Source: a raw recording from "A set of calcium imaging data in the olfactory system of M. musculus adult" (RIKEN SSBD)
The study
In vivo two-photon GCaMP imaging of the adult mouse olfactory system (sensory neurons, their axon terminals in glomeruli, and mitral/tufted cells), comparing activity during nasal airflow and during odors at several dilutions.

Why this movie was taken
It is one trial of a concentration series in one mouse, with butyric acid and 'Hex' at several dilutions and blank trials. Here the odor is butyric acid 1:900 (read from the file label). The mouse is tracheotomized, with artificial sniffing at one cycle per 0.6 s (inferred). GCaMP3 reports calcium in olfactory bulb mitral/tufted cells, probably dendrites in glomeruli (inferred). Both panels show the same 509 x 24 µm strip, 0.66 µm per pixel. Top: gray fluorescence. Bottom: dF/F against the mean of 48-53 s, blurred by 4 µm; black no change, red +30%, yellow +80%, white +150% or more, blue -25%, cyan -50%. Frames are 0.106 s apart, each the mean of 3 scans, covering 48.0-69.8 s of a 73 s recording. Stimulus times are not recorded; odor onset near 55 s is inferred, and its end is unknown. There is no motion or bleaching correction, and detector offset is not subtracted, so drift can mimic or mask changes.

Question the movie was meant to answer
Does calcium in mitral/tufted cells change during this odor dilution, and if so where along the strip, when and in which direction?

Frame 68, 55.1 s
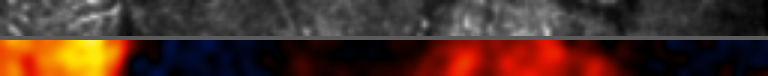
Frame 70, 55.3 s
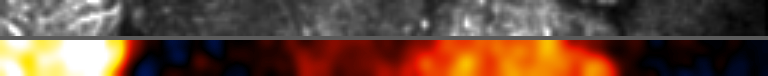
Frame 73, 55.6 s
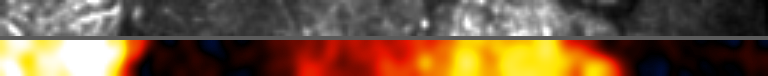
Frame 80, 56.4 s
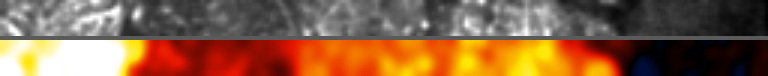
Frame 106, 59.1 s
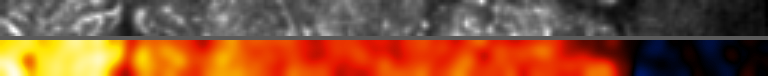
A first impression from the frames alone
Late, step-like recruitment: about two sniffs near rest, then a jump and sniff-by-sniff growth. Frames: this neuropil stays near rest at 55.1-55.6 s while the fibrous end is already near 150%. It shows a small step (about 8%) at 55.8 s, jumps to about 20% at 56.4 s, then grows to sniff peaks of about 60%, 71% and 77-78% by 58.3-58.9 s. The fibrous end does not grow over this time. Notes on the other trials of this mouse: it starts near 55.5 s at 1:100 and is silent at 1:8100. Established: mitral cells can show long-lasting, all-or-none glomerulus-wide depolarizations once input passes a threshold. Inference: the delay may be integration to such a threshold, or erosion of intraglomerular inhibition, rather than a slower odor arrival. A low-sensitivity receptor with slowly rising odor concentration at the epithelium is the main alternative.

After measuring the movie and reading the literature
A weakly sensitive smell unit joins in late
In one trial of one mouse smelling moderately diluted butyric acid, one patch of smell-processing tissue stayed nearly quiet for two sniffs and then built up over the next four, and it started sooner in the one trial with stronger odor; what makes it wait is not known.

In this strip four neighbouring territories, probably separate glomeruli, respond to butyric acid with different sensitivities. In the single trial at 1:900 the fibrous end and the tuft light up at 55.09 s and the inner-side territory one or two frames later, but the stretch beside the dark gap crosses threshold only at 56.36 s. Its sniff peaks run 3, 7, 34, 64, 73, 81% and then hold. The second sniff already carries a small real step, so a quieter baseline dates the onset to frame 75 instead of 79-80. Within the strip the territory is recruited in one frame, without lateral motion. Frame averaging and blur cannot produce a delay of this size. The inner-side territory also grows over four sniffs, so growth is not special to this stretch.

The delay follows dilution, with one trial per dilution: about 0.5 s after the fibrous end at 1:100, about 1.3 s at 1:900, no onset at 1:8100; 'Hex' and the blank also give none. The delayed rise is thus seen in 2 of 5 movies.

Why it waits is untested. Odor concentration and sensory-terminal calcium were not recorded. Low sensitivity and a steep recruitment range are well supported: a slope of 1 predicts a 1:8100 response that is not there. Something also builds up, since a step of odor fits this stretch worse than a rising drive (R2 0.78 against 0.96), beyond what the indicator adds. But rising odor and leaky neural integration have the same mathematical form, and the neighbouring inner-side territory does not follow the same rise (0.58 against 0.66 for a step), which counts against a shared odor curve. The reader's all-or-none form is not supported: drive grows in graded steps, the plateau is lower at 1:900 than at 1:100, and activity fades promptly, earlier at the lower concentration. The fibrous end shows the opposite offset trend, an overshoot at 1:100 is unexplained, and small odor-end bumps appear at 1:8100 and with 'Hex'. Fading lateral inhibition remains possible, since the tuft is strong where this stretch is silent and the reverse.

The likely source paper (Iwata et al. 2017, inferred) could not be read. The nearest paper opened, PMC8059884, reports facilitating glutamate input over successive inhalations, and recruitment of slowly increasing responses in weakly responsive glomeruli as concentration rises. What is left as new is a timing detail in one glomerulus. Sensory-terminal imaging with a recorded odor trace would separate the causes.

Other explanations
1. Circuit integration or threshold with memory (external tufted entrainment, facilitation, regenerative mitral depolarization): about 0.3. For: territory-wide jump within one frame; steep slope; rise per sniff after recruitment similar at both dilutions (about 66-77% gray); G3 does not share G2's rise. Against only the all-or-none, self-sustaining form: graded growth over 3-4 sniffs, concentration-dependent plateau, no persistence after offset.
2. Release from, or competition with, lateral inhibition: about 0.15. For: G4 falls as G2 rises at 1:900; G4 strong and G2 silent at 1:8100 and 'Hex'; G4 near silent and G2 strong at 1:100. Against: different sensitivities give the same ordering; G4 is already reduced in the first sniff at 1:900 (141 vs 270% at 1:8100), before G2 is active. Not testable here.
3. Indicator accumulation alone: about 0.03. Gives x1.4 (tau 0.5 s) of the x2.4 seen from the recruiting sniff; tau 1.2 s would give x2.4 by sniff 6 of recruitment, but within-sniff decay is mostly 0.45-0.75 s. Does not explain the silent sniffs.
4. Motion, focus or bleed: about 0.04. Interior columns are synchronous, and G2 is silent at 1:8100 with G1 similarly bright; axial motion unchecked.
5. Different odor arrival between trials: about 0.03. G1 starts at 54.98-55.09 s in 3 of 3 butyric acid trials.

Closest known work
Nearest, opened: PMC8059884 (passages read). Same: mouse glomeruli, successive inhalations; slow 'facilitating' glutamate input onto mitral/tufted cells (hexanoic acid is an example); in awake mice, raising concentration recruits slowly increasing responses in weakly responsive glomeruli (Fig 5E) while sensitive ones adapt; glutamate and calcium temporal indices correlate (r 0.87-0.90). It names rising odorant concentration at the epithelium and external tufted entrainment as possible causes. Left as new here: only the timing detail, a near-silent first two sniffs then a jump, with the delay shorter at the stronger dilution, in one glomerulus.
PMC12236928 (preprint, passages read): larger responses start earlier; concentration slope and dose-response steepness shape latency rank. Differs: within-sniff latencies.
PMC6397951 (passages read): onset latency is glomerulus-specific. Differs: ~150 ms spread, juxtaglomerular cells.
PMC6597857 (passages read): artificial inhalation dynamics; its reference list names all-or-none glomerular bursts (Shirley 2010), not opened.
PMC5684307 (opening only): primacy code.
PMC6397952 (opening only): responses to concentration change between sniffs.

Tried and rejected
Bleed, lateral motion, duplicated frames. Indicator accumulation alone. Self-sustaining plateau: no prolonged offset. Slope of 1 with a common rise: wrong at 1:8100. My own first reading, that the three-dilution fit favours a rising odor over integration, was dropped: the two are mathematically alike and G3 does not follow the same rise. A search for olfactometer rise times of butyric acid gave nothing usable.
Processing: each frame averages 3 scans (0.106 s), so onset is known to about one frame and the one-frame synchrony could hide up to ~0.1 s of spread; this averaging and the 4 µm blur cannot make a 1.3 s delay or 0.6 s steps. The onset frame by a 4 SD rule depends on baseline choice (79-80 or 75). The 48-53 s baseline and black level scale percentages, not the order of sniffs. The 24 µm strip cuts each territory, so glomerulus identity and whole-glomerulus recruitment are inferred. The excerpt starts at 48 s and contains the full onset.

